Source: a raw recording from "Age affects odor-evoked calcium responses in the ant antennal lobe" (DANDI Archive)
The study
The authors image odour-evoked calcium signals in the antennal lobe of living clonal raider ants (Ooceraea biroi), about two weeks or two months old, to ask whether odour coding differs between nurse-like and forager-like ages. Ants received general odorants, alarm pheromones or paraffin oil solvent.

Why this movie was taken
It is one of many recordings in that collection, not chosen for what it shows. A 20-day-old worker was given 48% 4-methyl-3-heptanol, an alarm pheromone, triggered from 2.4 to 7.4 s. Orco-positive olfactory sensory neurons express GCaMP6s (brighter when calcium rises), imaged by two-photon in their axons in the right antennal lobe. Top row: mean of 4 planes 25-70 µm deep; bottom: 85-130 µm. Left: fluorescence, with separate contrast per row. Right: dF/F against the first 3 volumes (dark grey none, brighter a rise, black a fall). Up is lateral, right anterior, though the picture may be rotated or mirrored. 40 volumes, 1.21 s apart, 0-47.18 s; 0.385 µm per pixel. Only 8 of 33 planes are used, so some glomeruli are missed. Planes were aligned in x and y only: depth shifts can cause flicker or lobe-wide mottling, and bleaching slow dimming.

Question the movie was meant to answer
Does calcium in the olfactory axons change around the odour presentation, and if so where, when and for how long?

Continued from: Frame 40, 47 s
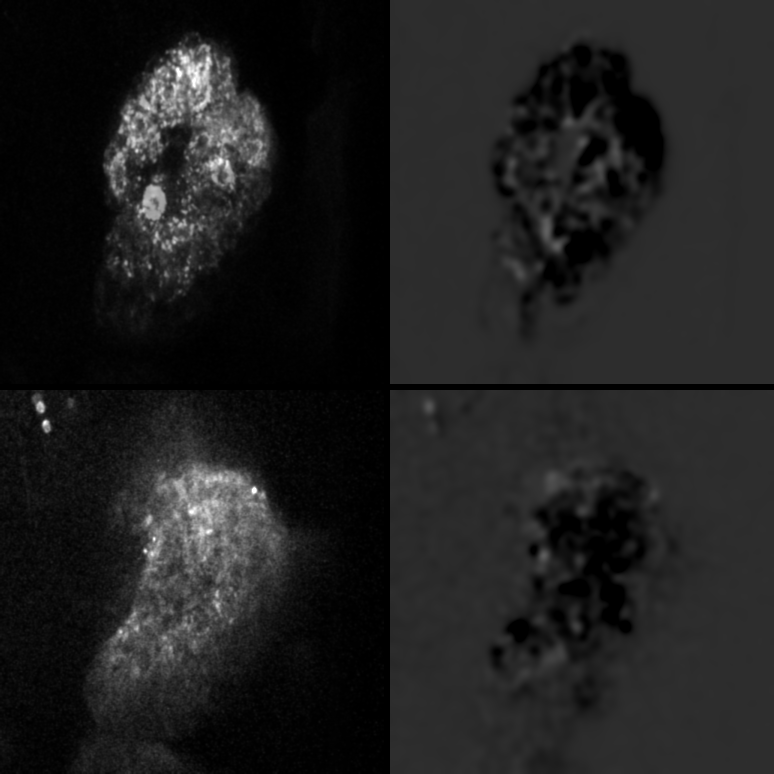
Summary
In the ant's antenna, odorant receptors paired with Orco turn odour binding into spikes. Those spikes raise calcium in axon terminals in the antennal lobe, where GCaMP6s reports the input reaching each glomerulus. In insects generally, axons sharing a receptor converge on one glomerulus, so a selective odour should light a few compact spots.

Before the trigger at 2.4 s, the axons showed only small paired gains and losses, probably from movement in depth. One deep lateral patch, about 6 µm across, rose faintly at 3.6 s and peaked at 4.8-6 s, with raw fluorescence about 70% above rest. It held about 60% of its peak at 9.7 s and 40% at 16 s, and was nearly gone after 22 s. A second deep patch at the anterior edge rose from about 8.5 s, reached about twice its resting fluorescence near 16 s and faded by about 40 s. These are the two plausible pheromone responses.

Other patches came and went, often together with changes in bodies outside the lobe, which fits tissue shifting through the slice. Lasting losses spread through the anterior and medial shallower axons and, later, the deeper lobe, probably through displacement plus bleaching.

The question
The movie answers this partly. Calcium probably rose in a few deep lateral axons, starting about 1 s after the trigger and strongest at about 5-6 s; the 5 s frame shows it best, against the nearly flat 0 s frame. It may also have risen in deep anterior-edge axons as the odour ended, best seen at 16 s. Each gain lasted well beyond the odour, with an uncertain end because the brain moved. Shallower axons gave no convincing rise, and their losses cannot be read as inhibition.

A second trial of this odour in the same ant repeated the anterior rise, weaker but in the same place and from about 10 s, and barely repeated the lateral one. Without a solvent trial, and with many planes missing, neither is confirmed and other glomeruli may have responded unseen.

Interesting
1. Several shallow glomeruli appear as rings around dark cores, clearest at 5 and 34 s. Sensory axons probably end in an outer shell; in a hornet, single axons enter through the glomerulus's outer rim (PMC5469875). I am fairly confident of the rings, less so of what fills them. Co-labelling projection neurons and local interneurons, with synaptic markers, would test this.

2. The anterior patch started only as the odour closed. It lies just outside a glomerulus that rises about 70% to 4-methyl-3-heptanone in another recording of this ant, yet that glomerulus does not brighten here. The two alarm compounds may therefore recruit neighbouring but different axons, which could help explain why ants find the ketone immediately repulsive but the alcohol attractive at first (PMC9941220). Fly sensory axons often respond at or after odour offset (PMC5960692). Confidence is low to moderate, because drift could bring a bright strand into view. Longer pulses, which should delay an offset response but not drift, and depth-corrected imaging would separate these.

3. The shallow anterior loss, strong by 22 s, survived the brief excursion at 31-33 s and reached nearly 40% by 47 s, while the compact glomerulus stayed bright. The same region dimmed slowly by about 25-30% in two other recordings of this ant, one with the ketone, so bleaching or displacement is likelier than suppression by this odour. Solvent trials with a calcium-insensitive second fluorophore would distinguish them.

